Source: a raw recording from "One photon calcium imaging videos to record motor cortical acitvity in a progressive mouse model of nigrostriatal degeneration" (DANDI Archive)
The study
The authors image primary motor cortex (M1) repeatedly, at several ages, in MitoPark mice, which gradually lose nigrostriatal dopamine neurons, and in controls, during a reach-to-grasp task. They ask how cortical activity and skilled movement relate to declining striatal dopamine.

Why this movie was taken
It is one of many sessions, here a control (non-parkinsonian) mouse, ncb1830, at the 18-week age point, not chosen for any event. AAV CaMKII-GCaMP6f labels excitatory neurons (brighter as calcium rises); cells are listed as layer 5 corticospinal. A head-mounted one-photon microscope views M1 from the side through a prism lens in the freely moving animal. Left: fluorescence with out-of-focus glow; blood vessels look dark. Right: local dF/F in the same field, minus its 25 px blur and zeroed at each pixel's 25th percentile, from -0.3% (black) to +3.6% (white); field-wide changes are removed, active neurons flash bright, and vessel edges can show with motion or width changes. Recorded at 20 Hz, 7 raw frames averaged per frame (about 0.35 s), 171 frames, 0 to 59.45 s, late in the session. No motion or bleaching correction applied here. Reach times and scale are not given; orientation may be rotated or mirrored.

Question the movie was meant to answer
Which places in the M1 field show calcium changes during a task session in a control mouse, when, and how often?

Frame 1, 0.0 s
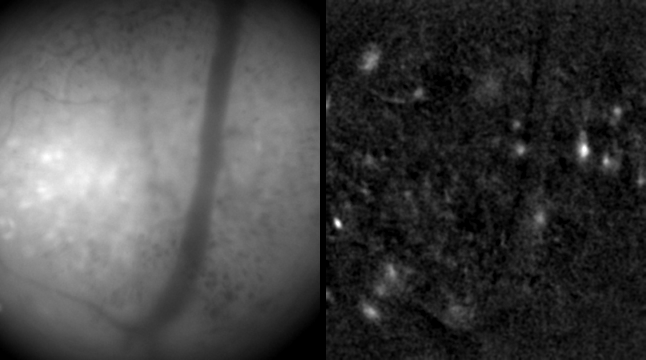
Layer 5 corticospinal neurons, the excitatory cells that send M1 output to the spinal cord, are probably the main source of signal here. When such a cell fires, calcium enters through voltage-gated channels and GCaMP6f brightens. It rises within tens to a hundred milliseconds and fades over several hundred, so each frame of about 0.35 s blends one or more spikes rather than resolving them. Nigrostriatal dopamine shapes this output indirectly, through basal ganglia and thalamus; the direct dopamine fibres in rodent M1 come mostly from the ventral tegmental area, with a smaller nigral share (PMC3791680). This control mouse shows which cells are active, and how often, with those systems intact.

At the start, activity is sparse: roughly a dozen compact, soma-sized spots stand above baseline, scattered on both sides of the large blood vessel. Two are about equally strong: a neuron beyond the vessel from the brightly glowing tissue, with a faint extension that may be its dendrite, and a small brilliant spot at the glowing tissue's outer edge. Broader, dimmer patches are probably cells out of focus. The glowing tissue has high resting fluorescence, probably from dense expression or better light collection, yet few strong transients inside it now, so baseline brightness does not equal firing. The thin curved streak follows a small vessel, so it probably reflects vessel movement. Whether the mouse is reaching is unknown.

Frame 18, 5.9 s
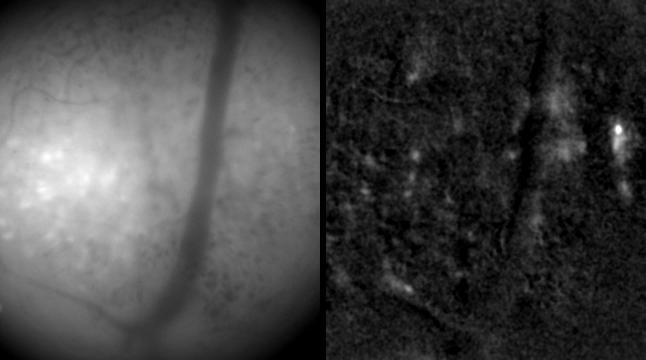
Individual corticospinal neurons take turns rather than firing as one population. A neuron at the glowing tissue's upper margin flashes first, at 1.4 s. A cell on the near side of the vessel follows at 1.7 to 2.1 s. The strong cell beyond the large vessel weakens until 1.4 s, then brightens to its maximum near 2.4 s, so it probably fired a fresh burst, unless an overlapping neighbour took over. Another cell farther out peaks near 2.8 s. The glowing-tissue neuron then fires again, more strongly, near 3.8 s, while the near-side cell has a second, weaker rise at 3.5 s. Most of these signals fade over the next 2 to 3 s, which is slow for an isolated GCaMP6f transient, so they probably follow bursts that tapered off rather than single spikes. Such staggered and repeated activity would suit cells contributing at different moments of behaviour, though no movement record tests this.

By 5.9 s these cells have dimmed. A bright soma with an elongated halo now dominates the far side, and diffuse patches appear beside the vessel. These could be out-of-focus cells or neuropil joining in, but the vessel edge is darkened now, as it was at 4.2 to 4.5 s, when the tissue was slightly displaced, so movement contributes.

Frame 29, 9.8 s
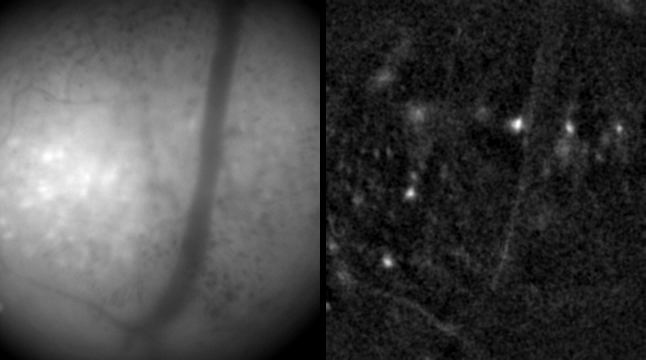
Corticospinal activity passes to a new, partly overlapping set of cells, extending the turn-taking seen earlier. The bright far-side soma is joined by a close neighbour at 6.3 to 6.6 s, and both then fade. A neuron below the glowing tissue brightens by 6.6 s and one within it by 7.3 s; both stay bright for over a second before declining. A cell at the near edge of the large vessel rises in two steps, to a plateau at 7.7 to 8.4 s and then a peak near 9.4 s, while another across the vessel becomes distinct at the same time. GCaMP6f rises much faster than that build-up, so the near-edge cell probably added a second, stronger burst to a first.

The neuron in the glowing tissue has a small spot beside it that brightens roughly a third of a second later and fades somewhat sooner. This lag favours a coactive neighbour, although an apical dendrite, which a prism's side view can capture, is not excluded.

The lower diffuse patch beyond the vessel persists at 7.7 s after the vessel's dark edge disappears, favouring out-of-focus calcium activity there over movement alone.

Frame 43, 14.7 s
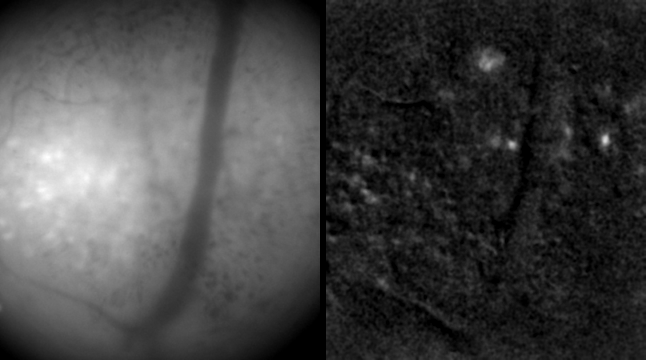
The corticospinal population keeps rotating its active members, with returns as well as newcomers and with both brief and prolonged responses. The neuron at the near edge of the large vessel and the two in and below the glowing tissue fade over about 2 to 3 s, so their firing probably tapered off. As they decline, the neuron at the glowing tissue's upper margin that fired near 1.4 and 3.8 s fires again, peaking at 11.2 s and weakening by 12.2 s. Overall activity is then at its lowest, with only a few dim spots left near 12 s. Another neuron, between that cell and the vessel, is bright only at 14.0 s, which fits a short burst. In contrast, a cell on the far side stays bright from 12.9 to 14.7 s, with a slight dip at 14.0 to 14.3 s and a fresh rise at 14.7 s, outlasting a single GCaMP6f transient and suggesting repeated spiking.

At 14.7 s a broad patch brightens where faint signal appeared at 11.5 s. It is probably one or more out-of-focus cells, or dendrites, becoming more active. The simultaneous dark edges of the vessels indicate tissue movement or a vessel width change, so the clustered speckles in the glowing tissue may be shifted resting fluorescence rather than synchronous firing.

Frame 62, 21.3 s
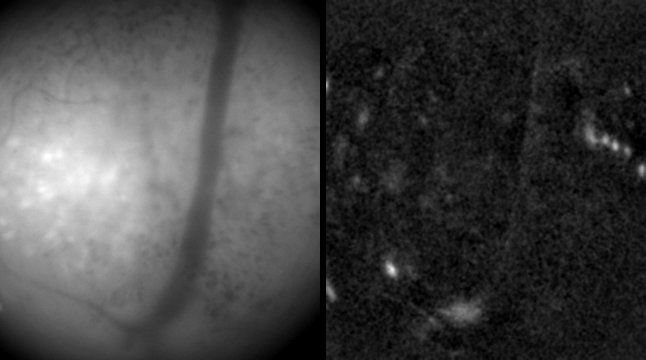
The corticospinal population keeps changing its active members, but one far-side neuron fires unusually persistently. That neuron, bright since 12.9 s, peaks at 15.7 s, dips at 16.8 s just after a small spot beside it brightens, then reaches a higher peak near 17.8 s. GCaMP6f would have faded over that time, so spiking renewed. From 18.2 s it declines smoothly, and is still clear at 19.2 s. Two neurons between the glowing tissue and the upper small vessels flash meanwhile, peaking at 17.5 and 17.8 s, and are nearly gone by 20.3 s. Farther out, another far-side neuron switches on at 17.8 s, peaks at 18.5 s and fades over about 2 s.

From 20.3 s others appear around the weakened persistent cell, and by 21.3 s it sits within a beaded row. The row could be neighbouring somata or a calcium-filled dendrite, although a moving bright particle could leave a similar trail in averaged frames. A neuron below the glowing tissue also brightens from 19.9 s. The broad patch where vessels join rises at 19.9 s and peaks near 21.0 s with almost no displacement, so out-of-focus cells are likelier than vessel change.

The speckles in the glowing tissue vanish with the vessel edges by 15.7 s, supporting movement at 14.7 s.

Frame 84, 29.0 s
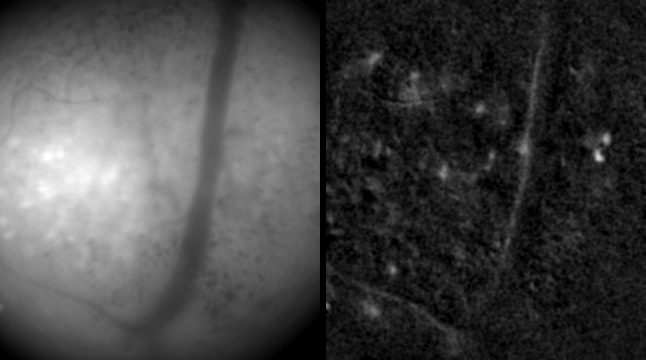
Corticospinal activity now spreads over more neurons at once, though they still start and stop at different times. From 22.0 s a cluster near the upper small vessels switches on. One member leads, peaking at 22.4 s; its neighbour takes over, peaks at 23.8 s, dims by about two thirds at 25.9 s and brightens again to a second peak at 26.9 s, so it fired at least two bursts. Closer to the large vessel, one neuron flashes at 25.2 to 25.5 s and a neighbour is bright from 26.6 to 27.6 s. The neuron below the glowing tissue fades by 23.8 s, then brightens again by 25.2 s, a second burst.

On the far side, beads from the earlier row persist or reappear at the same positions through 29.0 s, which argues against a moving particle. Two of them now fire out of step: the lower one at 23.8 to 24.1 s and again at 28.3 to 28.7 s, the formerly persistent one at 24.1 s and more strongly at 26.2 to 26.6 s. Such separate timing favours neighbouring somata over segments of one dendrite. A thin process leading to these cells by 26.6 s could be an apical dendrite filling with calcium.

By 29.0 s most cells dim. Bright vessel edges signal renewed movement or vessel change, leaving the spot on the large vessel's edge and the fine speckle in the glowing tissue doubtful as firing.

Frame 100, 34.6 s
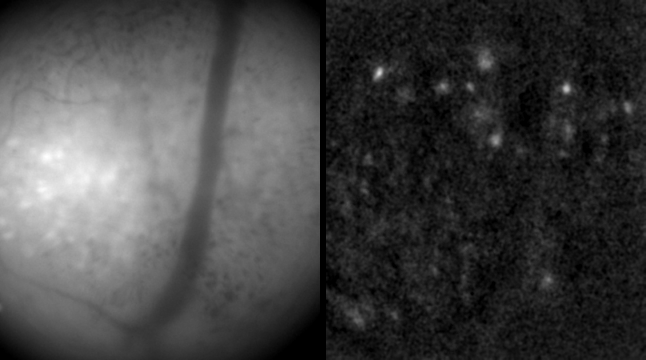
Corticospinal activity runs as overlapping bouts on both sides of the large vessel, some lasting several seconds. On the far side, more neurons join the surviving pair by 30.1 s, and about five are distinct by 30.8 s. They drop out at different times and are mostly dim by 33.6 s. Nearby cells may share input, although one-photon glow could make neighbours look more coactive than they are. In the glowing tissue, one neuron flashes briefly at 30.4 s and is gone by 31.5 s.

The spot on the large vessel's edge, earlier doubted, stays in place through 30.1 to 32.9 s while the edge signal is nearly absent, so it is probably a neuron firing repeatedly. Its near-side neighbour appears by 31.1 s, peaks near 32.9 s, fades by 34.3 s and rises again at 34.6 s, as the vessel-edge cell nearly vanishes. A cell near the upper small vessels fades by 31.8 s, then returns by 32.5 s, probably a second burst.

A brief sideways tissue shift at 33.2 s lights the vessel edge and speckles the glowing tissue, so extra brightness at that moment is unreliable. By 34.6 s new cells light up on both sides, so the active set is turning over again. Without reach times, these bouts cannot be tied to movement.

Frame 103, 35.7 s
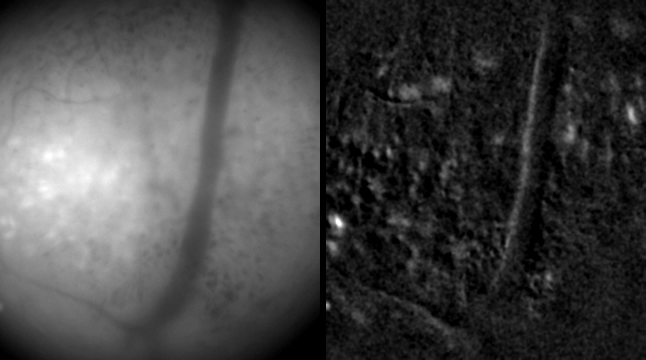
The tissue shifts relative to the lens as several of the neurons active at 34.6 s go quiet. From 35.0 to 35.7 s the large vessel's near edge brightens while its far side darkens. Dilation or constriction should change both edges in the same direction, so a sideways displacement is more likely, and the paired light and dark edges on a small upper vessel agree. The mouse may have moved its head or body, but nothing here identifies a reach.

The neuron near the upper small vessels, the near-side cell and a far-side cell across from it were at their brightest near 34.6 s, before the shift, and fade smoothly through 35.7 s. Their firing probably fell; blur or a change in focus may add a little. Farther out, two spots brighten by 35.7 s, possibly new bursts.

The speckle in the glowing tissue is probably shifted resting fluorescence. The brilliant spot at that tissue's outer edge lies by a bright resting structure, but it rises about 6% within 0.7 s while the tissue moves by only about half a pixel, and correcting that shift removes little of the rise. Calcium entry is therefore the likelier cause, unless focus also changed.

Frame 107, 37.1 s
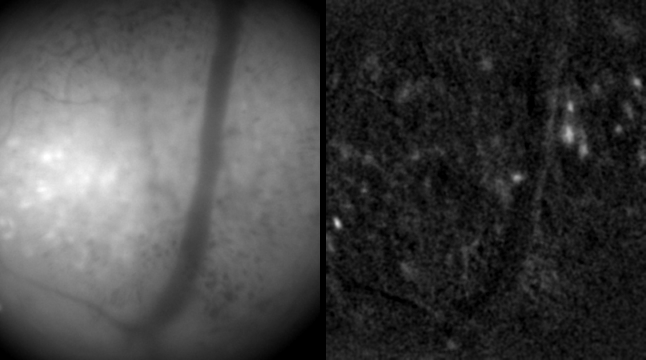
Three neighbouring corticospinal neurons on the far side of the large vessel become active together. The middle one leads and is already visible at 35.7 s. The other two strengthen by 36.4 s, and all three stay bright to 37.1 s. The rise survives at 36.0 and 36.7 s, when the vessel edge nearly disappears, so calcium entry explains it better than movement. Shared input could recruit such neighbours, although a dendrite linking two of the spots is possible.

Farther out, an elongated cell fades by 36.4 s as a small neighbour lights up, so turnover continues locally. At the large vessel's near edge, a cell appears abruptly at 37.1 s beside a diffuse glow, probably a new burst with out-of-focus signal.

The tissue shifts back and forth, its edge signal returning at 36.4 s. The brilliant spot doubted earlier persists between shifts and dims by 37.1 s, making real calcium activity more likely there.

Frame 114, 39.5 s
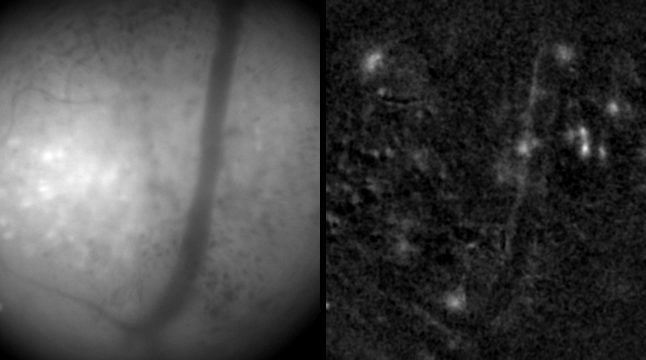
Corticospinal activity recruits widely separated neurons within about a second while the older far-side group reorganises. In that group the upper cell drops out by 38.5 s, and the middle one strengthens briefly at 38.1 s before weakening. The lower neighbour dims until 38.5 s, as a spot just above it rises from 37.4 s to a strong peak at 38.1 s, visible even in the raw fluorescence. Only when that spot has begun to decline does the lower one brighten again, peaking near 39.2 s. Their opposite timing favours two cells firing in turn over one cell and its dendrite.

Near 38.1 s a neuron in the glowing tissue flashes. By 38.5 s a neuron near the upper small vessels and one high on the far side switch on, followed at 38.8 s by a cell near the large vessel's bend. All three last through 39.5 s. Two small spots beside the small vessel peak at 38.8 s and fade while its dark edge persists, favouring brief calcium bursts over movement. The vessel-edge neuron from 37.1 s fades, and a different one appears by 39.2 s.

The tissue stays slightly displaced from 38.5 s, so the speckle in the glowing tissue is again weak evidence of firing. Near-simultaneous recruitment with this shift could be movement-related, but that is a guess.

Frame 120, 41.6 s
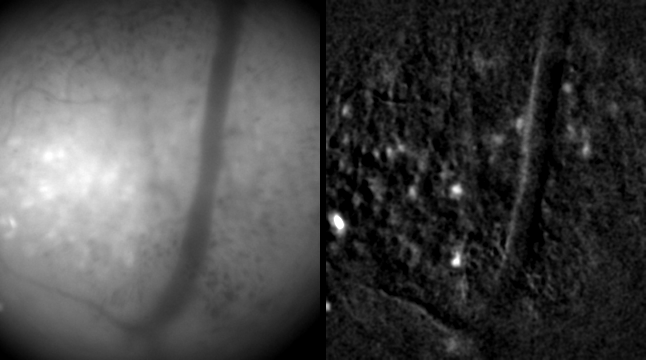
Corticospinal activity passes from the widespread set of 39.5 s to a few different neurons. As the tissue settles at 39.9 to 40.2 s, the speckle in the glowing tissue vanishes, but the far-side group, the high far-side cell and the cell near the vessel's bend persist, which supports real calcium activity in them. They are already past their peaks and keep fading through 40.6 s, when a larger displacement begins, so reduced spiking explains most of their loss and blur may add to it.

Two neurons, beside and below the glowing tissue, then emerge by 41.3 s and brighten strongly by 41.6 s. The displacement hardly changes between 40.9 and 41.6 s, so it cannot explain the rise and fresh spike bursts are likelier. The two are far apart yet rise in step, so they may share input; branches of one cell are another possibility, though no process is visible between them. A cell on the vessel's near edge also appears, above the one active at 39.5 s, and a far-side cell peaks near 41.3 s, then dims.

The brilliant spot at the glowing tissue's outer edge grows from 40.9 s and brightens in raw fluorescence too. It keeps climbing while the displacement is steady, so calcium is the likelier cause.

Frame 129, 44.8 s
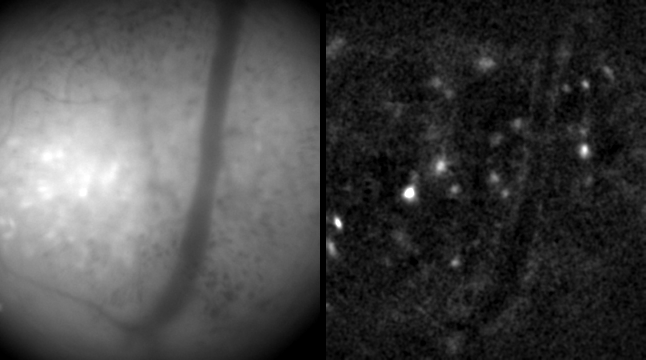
Corticospinal activity shifts to another set of neurons on both sides of the large vessel, and much of it outlasts the tissue displacement. The two cells that fired beside and below the glowing tissue at 41.6 s decline together by 42.7 s and share a small second rise near 44.1 to 44.4 s, so whatever drives them still acts on both. A neighbour in that tissue brightens from 42.0 s and stays strong to 44.8 s, too long for one brief GCaMP6f transient, so it probably kept spiking. A faint process extends from it, consistent with an apical dendrite. Next to it, a diffuse patch builds into a distinct neuron by 44.8 s.

On the far side, one cell becomes dominant by 43.4 s and stays bright, while a spot on the vessel's near edge at 43.7 s is gone by 44.8 s.

By 44.8 s the vessel edges and speckle have faded, leaving several dim near-side cells. Some probably began firing; others may have become visible as focus returned. The brilliant outer-edge spot peaks near 42.0 s and decays smoothly while the displacement holds until 44.1 s, so calcium rather than position sets its brightness.

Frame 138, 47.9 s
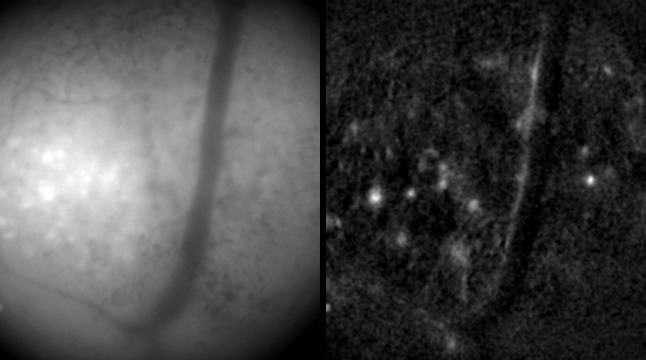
Corticospinal activity is handed on gradually within the glowing tissue: the strong neuron and its neighbour decline while nearby cells take over. The neighbour peaks at 45.1 s and then fades. The strong one holds its level to about 45.5 s, then shrinks and dims through 47.9 s, and its faint process disappears by 46.2 s, so its spiking probably tapered off. Another cell farther into that tissue appears weakly by 45.5 s, dips at 46.2 s and is brightest by 47.6 to 47.9 s, probably a renewed burst. A dimmer cell below them stays active from 45.5 s.

On the vessel's near side, a neuron peaks at 45.8 to 46.2 s as the edge signal fades, so calcium explains it better than movement. Across the vessel, a neuron high on the far side is active from 44.8 to about 46.9 s, the dominant cell wanes, and another just below it is clear by 47.9 s.

By then the vessel's near edge is bright and its far side dark, indicating renewed displacement. A compact spot between the glowing tissue and vessel may be a new burst, but the ring and clustered spots among bright resting structures could be shifted fluorescence.

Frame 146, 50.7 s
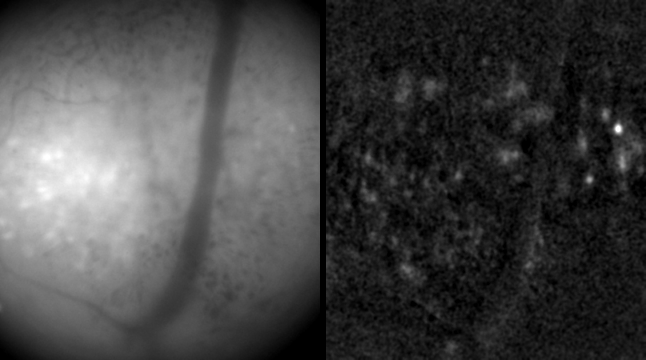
Corticospinal activity moves from the glowing tissue to the large vessel's near edge, then to the far side. The displacement peaks at 48.3 s and has largely reversed by 49.0 s. The ring vanishes with it, supporting shifted resting fluorescence, whereas the glowing-tissue neuron and the compact spot nearer the vessel remain, though dimmer, so both probably carried real calcium signals that were declining. The brilliant outer-edge spot stays dim even at 48.3 s, when the shift is as large as at 41 s, so its earlier brightness was calcium rather than displacement.

With the edge signal nearly absent at 49.0 s, a near-edge neuron is already bright, peaking at 49.3 s. A neighbour just below peaks at 49.7 s, as a second, smaller displacement begins; the neighbour was dimmer during the larger shift at 48.3 s, so calcium explains most of its signal. Both fade sharply by 50.4 s, suggesting short, staggered bursts. Diffuse patches nearby and by the upper small vessels are probably out-of-focus cells or neuropil.

On the far side, the established cell weakens after 49.7 s while one farther out, faint at 49.0 s, is bright from 49.3 to 50.7 s and shows in raw fluorescence, so it probably kept spiking. An elongated patch below it, strongest at 50.7 s, could be neighbouring somata or a dendrite.

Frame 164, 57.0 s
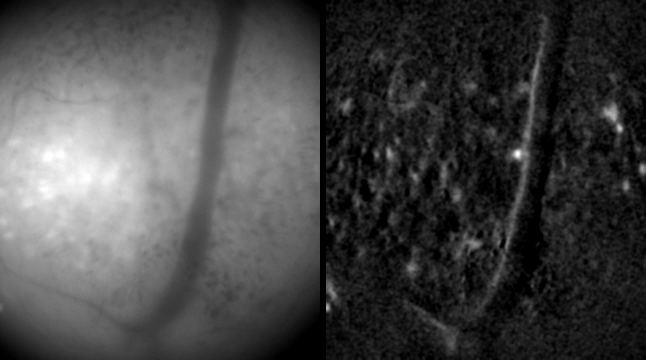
Corticospinal activity stays distributed, with a bout in the glowing tissue and longer ones on both sides of the large vessel. A neuron in the glowing tissue switches on by 51.1 s, stays strong past 52.8 s and fades by 54.9 s, so its spiking probably tapered off. The near-edge neuron, distinct from 52.8 s, fires in successive bursts: a first peak at 53.2 s, then stronger ones near 54.6 and 55.6 to 56.0 s with a dip between, all with little vessel-edge signal. A cell above it, bright at 53.9 to 54.9 s, has a tail that may be a dendrite. On the glowing tissue's upper margin another neuron flashes at 54.2 s.

On the far side, the cell dominant at 50.7 s is overtaken by its upper neighbour by 51.8 s but stays bright until about 52.5 s, so the two overlap. It is dim by 53.9 s and fires again at 55.6 s, while the upper one remains active through 57.0 s, probably by repeated spiking. Spots in the row below vary separately, favouring several cells over one dendrite.

At 57.0 s the vessel's paired bright and dark edges signal strong displacement, making the new speckle and upper ring doubtful as firing. The near-edge and far-side cells persist but weaken, perhaps partly through blur.

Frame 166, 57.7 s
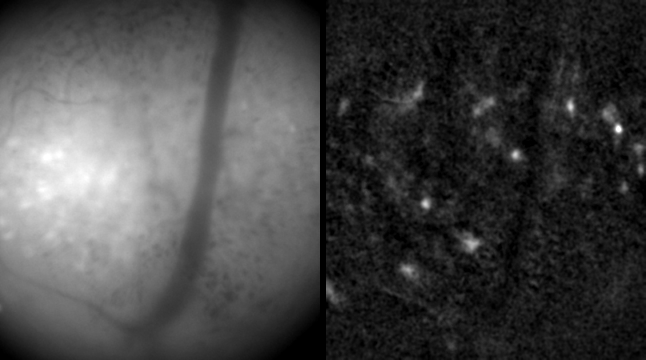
Several corticospinal neurons become active within less than a second on both sides of the large vessel, joining cells that were already firing. The cell between the glowing tissue and the vessel's bend brightens by 57.4 s while the vessel edge is still displaced, and a far-side cell close to the vessel goes from faint to bright by 57.7 s. This favours fresh spike bursts. A compact neuron at the glowing tissue's margin appears only at 57.7 s, as the displacement reverses, so returning focus may have helped reveal it. An elongated patch near the vessel could be two cells or a dendrite.

In the older far-side pair, the lower member strengthens as the upper one dims, so they are probably separate cells. The near-edge neuron outlasts the vessel-edge signal, confirming real calcium activity there.

The speckle and upper ring vanish, supporting shifted resting fluorescence. The spot beside the former ring brightens by 57.4 s and may be a neuron, but the curved streak now attached to it follows a small vessel.

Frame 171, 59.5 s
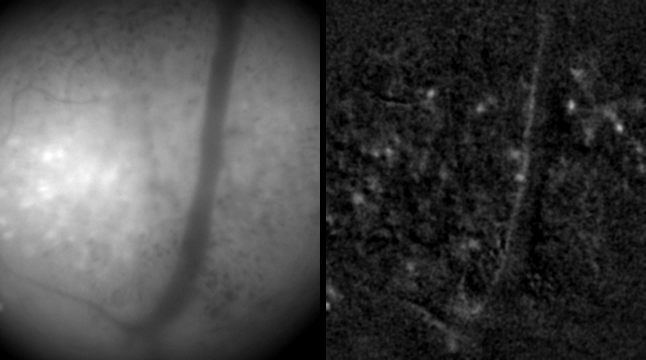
Corticospinal activity is handed on once more, then dims as the tissue shifts at the end of the recording. The compact neuron at the glowing tissue's margin fades by 58.4 s with almost no displacement, so calcium decay explains its loss better than defocus. At the vessel's near edge, one neuron weakens as its lower neighbour appears at 58.4 s and outshines it through 59.1 s, an order resembling that near 49 s. The far-side cell close to the vessel stays bright from 58.1 to 59.1 s, probably by repeated spiking. The elongated patch's two ends change unequally, favouring two cells.

The broad patch near the vessel junction strengthens at 58.4 to 58.8 s while edges are weak, favouring out-of-focus cells or neuropil here.

By 59.5 s paired vessel edges and speckle return, so blur may add to the dimming. Across the minute, scattered neurons showed brief or repeated bouts; their relation to reaching remains untested.

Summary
Corticospinal neurons carry M1 output to the spinal cord; spiking admits calcium, which GCaMP6f reports. In this control mouse, scattered neurons were active in overlapping bouts, never as one population. About a dozen spots stood out at 0 s, and the active set then kept changing, with cells often returning. Activity was sparsest near 12 s. Some cells flashed for about a second; a far-side neuron lit up at 12.6 s and stayed bright, with a dip at 16.8 s and its highest peak at 17.8 s, to about 20 s, then burst again near 24 and 26 s. A row of far-side spots was clear at 21.3 s, and activity spread to more cells by 22-29 s. Three far-side neighbours were bright together at 37.1 s, widely separated cells joined at 38.1-39.5 s, and activity in the glowing tissue was prominent at 41.6-47.9 s. Near-edge and far-side bouts followed, with another recruitment at 57.4-57.7 s before signals dimmed at 59.5 s. The tissue shifted repeatedly by less than one pixel, most at 35.7, 40.6-44.1, 48.3 and 57.0 s, which made vessel edges, rings and speckle unreliable as firing. A brilliant spot at the glowing tissue's outer edge survived correction for these shifts, so it probably reported calcium.

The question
The movie answers it partly. Calcium changes occurred on both sides of the large vessel, within and below the glowing tissue, and near the upper small vessels. Frames at 0, 21.3, 37.1 and 47.9 s show different active sets. Depending on the threshold, roughly 80 to 130 positions brightened clearly, typically 5 to 11 at a time; about 40 to 65% of them did so more than once. A typical bout lasted about 2 s, most between 0.7 and 6 s. The fewest were active at 10-20 s and the most at 40-50 s, although displacement was also greatest then and may inflate that count. "How often" remains approximate: blended frames do not count spikes, overlapping cells are not separated, and the percentile baseline hides steady firing. Relation to reaching is unanswered.

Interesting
1. Some neurons stayed bright for seconds (12.6 to about 20 s; 42.0 to about 47 s) while others only flashed. They could have different roles, such as holding posture versus brief movement phases. Prolonged signal is fairly certain, and at least the first case was built from repeated bursts; its role is a guess. Motion-corrected, spike-inferred traces aligned to video would test it.

2. Far-side neighbours were often active in the same period (30.8, 37.1 s), yet stopped separately, and over the minute close neighbours were no more correlated than distant ones, though removing local glow could hide some shared signal. In contrast, two spots far apart, beside and below the glowing tissue, rose and fell almost identically (correlation about 0.94), together at 0.3 s and again from 41.3 to 45 s. They may share input, or be parts of one cell, although no connecting process is visible. Two-photon imaging, or tracking the pair across the session, would help.

3. An upper near-edge neuron gave way to its lower neighbour near 49 s and again near 58.4 s. A fixed sequence is doubtful: at 37.1, 43.7 and 47.2 s the lower cell brightened without a clear preceding bout in the upper one. Two examples may be chance. Tracking both cells across the full session, with shuffled event times and reach timing, would test it.

